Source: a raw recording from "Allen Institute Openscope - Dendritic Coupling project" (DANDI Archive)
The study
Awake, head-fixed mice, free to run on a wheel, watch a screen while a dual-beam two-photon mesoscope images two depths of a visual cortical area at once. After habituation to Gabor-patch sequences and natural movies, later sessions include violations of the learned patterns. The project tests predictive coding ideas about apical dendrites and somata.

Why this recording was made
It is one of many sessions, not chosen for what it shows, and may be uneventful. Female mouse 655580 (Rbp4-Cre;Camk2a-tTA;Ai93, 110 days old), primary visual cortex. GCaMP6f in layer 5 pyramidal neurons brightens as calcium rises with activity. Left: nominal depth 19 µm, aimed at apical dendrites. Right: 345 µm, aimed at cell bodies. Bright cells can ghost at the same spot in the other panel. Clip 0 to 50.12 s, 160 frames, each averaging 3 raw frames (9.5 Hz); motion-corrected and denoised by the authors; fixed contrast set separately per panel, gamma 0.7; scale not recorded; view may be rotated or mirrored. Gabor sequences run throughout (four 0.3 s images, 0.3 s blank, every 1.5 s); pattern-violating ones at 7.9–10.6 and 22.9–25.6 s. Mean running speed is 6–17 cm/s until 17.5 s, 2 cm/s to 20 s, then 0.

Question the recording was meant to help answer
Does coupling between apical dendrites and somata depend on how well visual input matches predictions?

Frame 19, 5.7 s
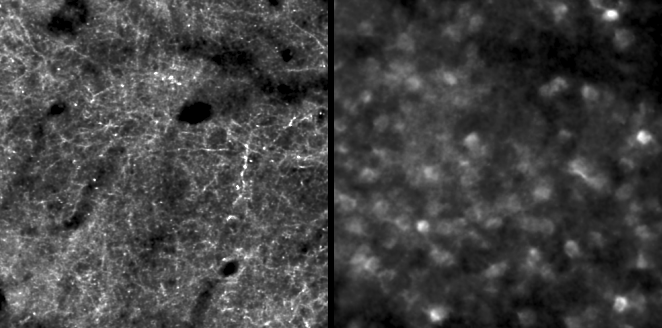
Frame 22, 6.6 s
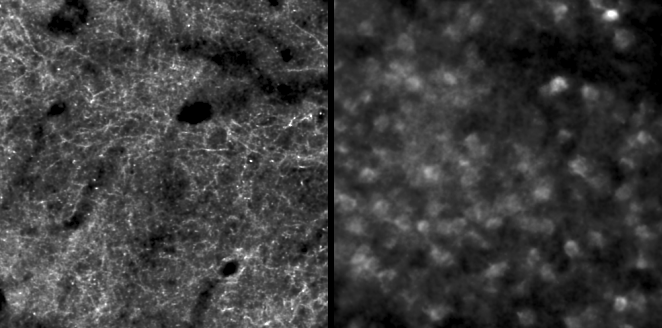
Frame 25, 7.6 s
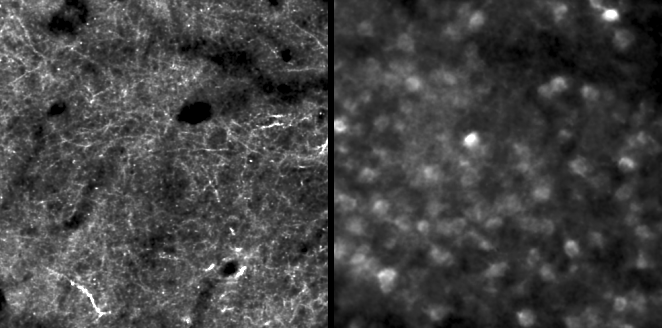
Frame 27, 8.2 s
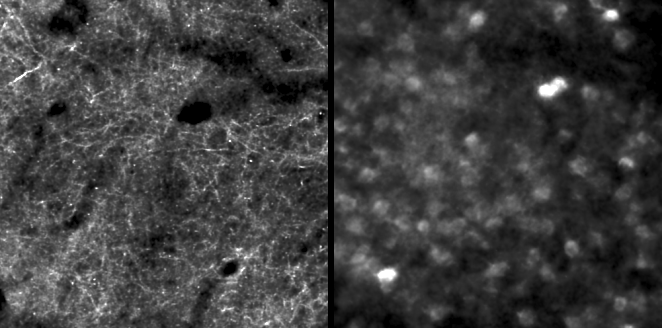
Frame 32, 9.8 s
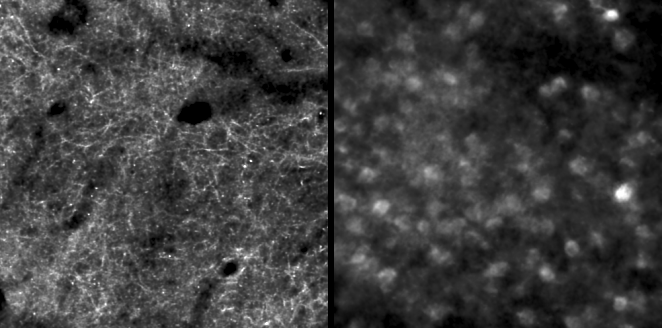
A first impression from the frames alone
A margin tuft branch fires with a soma and an oblique process during running, then recurs as beads without them in stillness. Seen: at about 5.7 s and 13.6 s, while the mouse runs, the margin branch, the marginal soma beneath it and the oblique deep process are all bright. The soma and the process are also both raised around 2.8–3.2 s. After the mouse stops, the same branch lights again (31.2, 38.5, 40.0–41.3 and 44.1–44.8 s), now mostly as a thin row of beads. In the frames shown, neither the soma nor the oblique process clearly joins. Inference: the process may be a dendrite of this soma, a link the notes did not make. The branch may also change from fills shared with the soma to local dendritic events in stillness, or to failed forward propagation. This matters because earlier work found strong coupling and almost no isolated tuft events [PMC6974354]. Against it: the oblique process at 16.7–17.0 s had no tuft partner, two neurons may overlap here, and a shift of the focal plane could hide the soma and process.

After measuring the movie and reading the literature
Tuft branch and nearby soma only sometimes coincide
In one mouse, a dendrite branch near the brain surface and a cell body roughly below it lit up together in 2 of the branch's 3 events during running and 0 of 3 at rest, but each also lit up alone during running, so these clips do not show a switch at rest, and whether the two belong to one cell is untested.

The claim is that a layer 1 tuft branch fires with a deep soma and an oblique process in running, then alone and beaded in stillness. That would suggest a switch from whole-cell to local dendritic events. The test it most needs, tracing the three structures in a z-stack, cannot be run, so parentage is untested.

Seen: the branch has six events, three in running and three in stillness. The soma joins 2 of 3 in running and 0 of 3 in stillness. One reported time, 38.5 s, is another dendrite that does not overlap it.

The contrast weakens when all events are counted. In running, one branch event lacks a new soma event, and two of four large soma events lack the branch. In stillness the soma fires above threshold only once, alone, at 45.7 s, so it has not left focus; with so little firing, chance predicts about 0.1 joint events, and zero of three says little about coupling. Beading mostly follows size: the weak running event is as patchy as the weak still ones, and the large still event fills the lower-left arm like the running ones. Against this, its upper-left arm is filled less.

The same branch and soma were found in rec_15984784, three days earlier, running throughout. There 2 of 4 branch events join within one frame and 3 of 4 within two (p = 0.06 and 0.025). Soma-less branch events therefore occur in running, but branch and soma are also associated more than chance at the wider window. They share a long silence too. Other deep cells correlate as well or better, so I put separate cells at 0.65 and one partly coupled neuron at 0.25.

The process accompanies 4 of 4 large soma events in the main clip within two frames (p = 0.036), which supports the first reader, but 1 of 4 earlier, and its order varies. I leave it open.

Processing could matter. Three-frame averaging (0.31 s) blurs order and can merge events; the authors' denoising could suppress weak somatic signals or smear dendrites; display clipping saturates large events. The 50 s excerpt, 480 of 37,455 raw frames, has one run-to-still transition, so state is confounded with time. These steps are unlikely to create transients of 7-24 SD, but they and the excerpting could create the apparent contrast.

The nearest paper, PMC6974354, used identified V1 layer 5 cells: isolated tuft events were rare and small, many somatic events attenuated, and locomotion did not change coupling. Nothing here is established beyond that, and one unidentified pair in one mouse cannot challenge it.

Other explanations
1. Same neuron, partly coupled in every state: 0.25. FOR: the associations and shared silence above. AGAINST: large soma events at 2.8 and 16.2 s with no branch signal, and an 18.6 SD branch event at 40.4 s with a flat soma.

2. Same neuron with a switch to local tuft events in stillness (first reader): 0.05. FOR: 2 of 3 against 0 of 3 (Fisher p = 0.20; pooled with the earlier clip by a looser, by-eye window, 5 of 7 against 0 of 3, p = 0.08); weaker upper-left arm at 40.4 s. AGAINST: soma-less branch events in running in both clips; one still event fills the lower-left arm fully; bead contrast overlaps.

3. Process is a dendrite of the soma: about 0.3, independent of the above. FOR: 4 of 4 soma events matched within two frames in the main clip (p = 0.036). AGAINST: order varies, with the process leading at 13.2 s and lagging by one to three frames at 3.1 and 16.6-16.9 s; only 1 of 4 in the earlier clip, though there the process may lie outside the plane.

4. Focus shift: about 0.03 for the soma, which is visible and fires at 45.7 s. Not excluded for the thin process, unresolved in the quiet averages.

5. Crosstalk: 0.02; positions and traces differ.

6. A dim soma-like blob under the branch is its soma: about 0.15, nested in the separate-cells account. FOR: r = 0.74 in the earlier session. AGAINST: no signal at 4.4, 40.4, 44.6 s and only 0.02 at 31.3 s; it lags by one to two frames.

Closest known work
PMC6974354 (opened, passages read) is nearest. Same: V1 layer 5 tuft and soma GCaMP in awake mice, still and running. It reports about 3% branch-specific events, limited to the smallest amplitudes; about 40% of somatic events attenuated towards the tuft; almost all tuft events visible in the soma; no effect of locomotion on coupling. Differs: sparse labelling, so soma and tuft are known to be one cell. What is left as new here: nothing established; only an unidentified branch-soma pair.

PMC10860604 (opened, passages read). Same: Gabor violations and project lineage. Differs: somata and dendrites from different neurons.

PMC13537764 (opened for keywords only, no match). Tuft and soma encoding in frontal layer 5; different area and question.

PMC10192216 (not opened; abstract). Data descriptor of the earlier project.

Beaulieu-Laroche et al. 2019 (not opened; known here only as cited in PMC6974354).

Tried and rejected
- Beads as a mark of stillness: not supported with a mask from all six events; an earlier mask from one running event had exaggerated it. The upper-left arm is a remaining exception.
- Partner at (33,97): 4 of 6 branch events in the main clip, r = -0.05 at the matched place earlier.
- 38.5 s as a branch event: rejected.
- Image shift: rejected.
- My own earlier statement that the process belongs to neither cell: withdrawn after a check, now left open.
- A check failed (script error, redone in 19); a check gave no match.
- Could not be run: z-stack tracing, full session at 9.5 Hz, raw undenoised data, axial position.

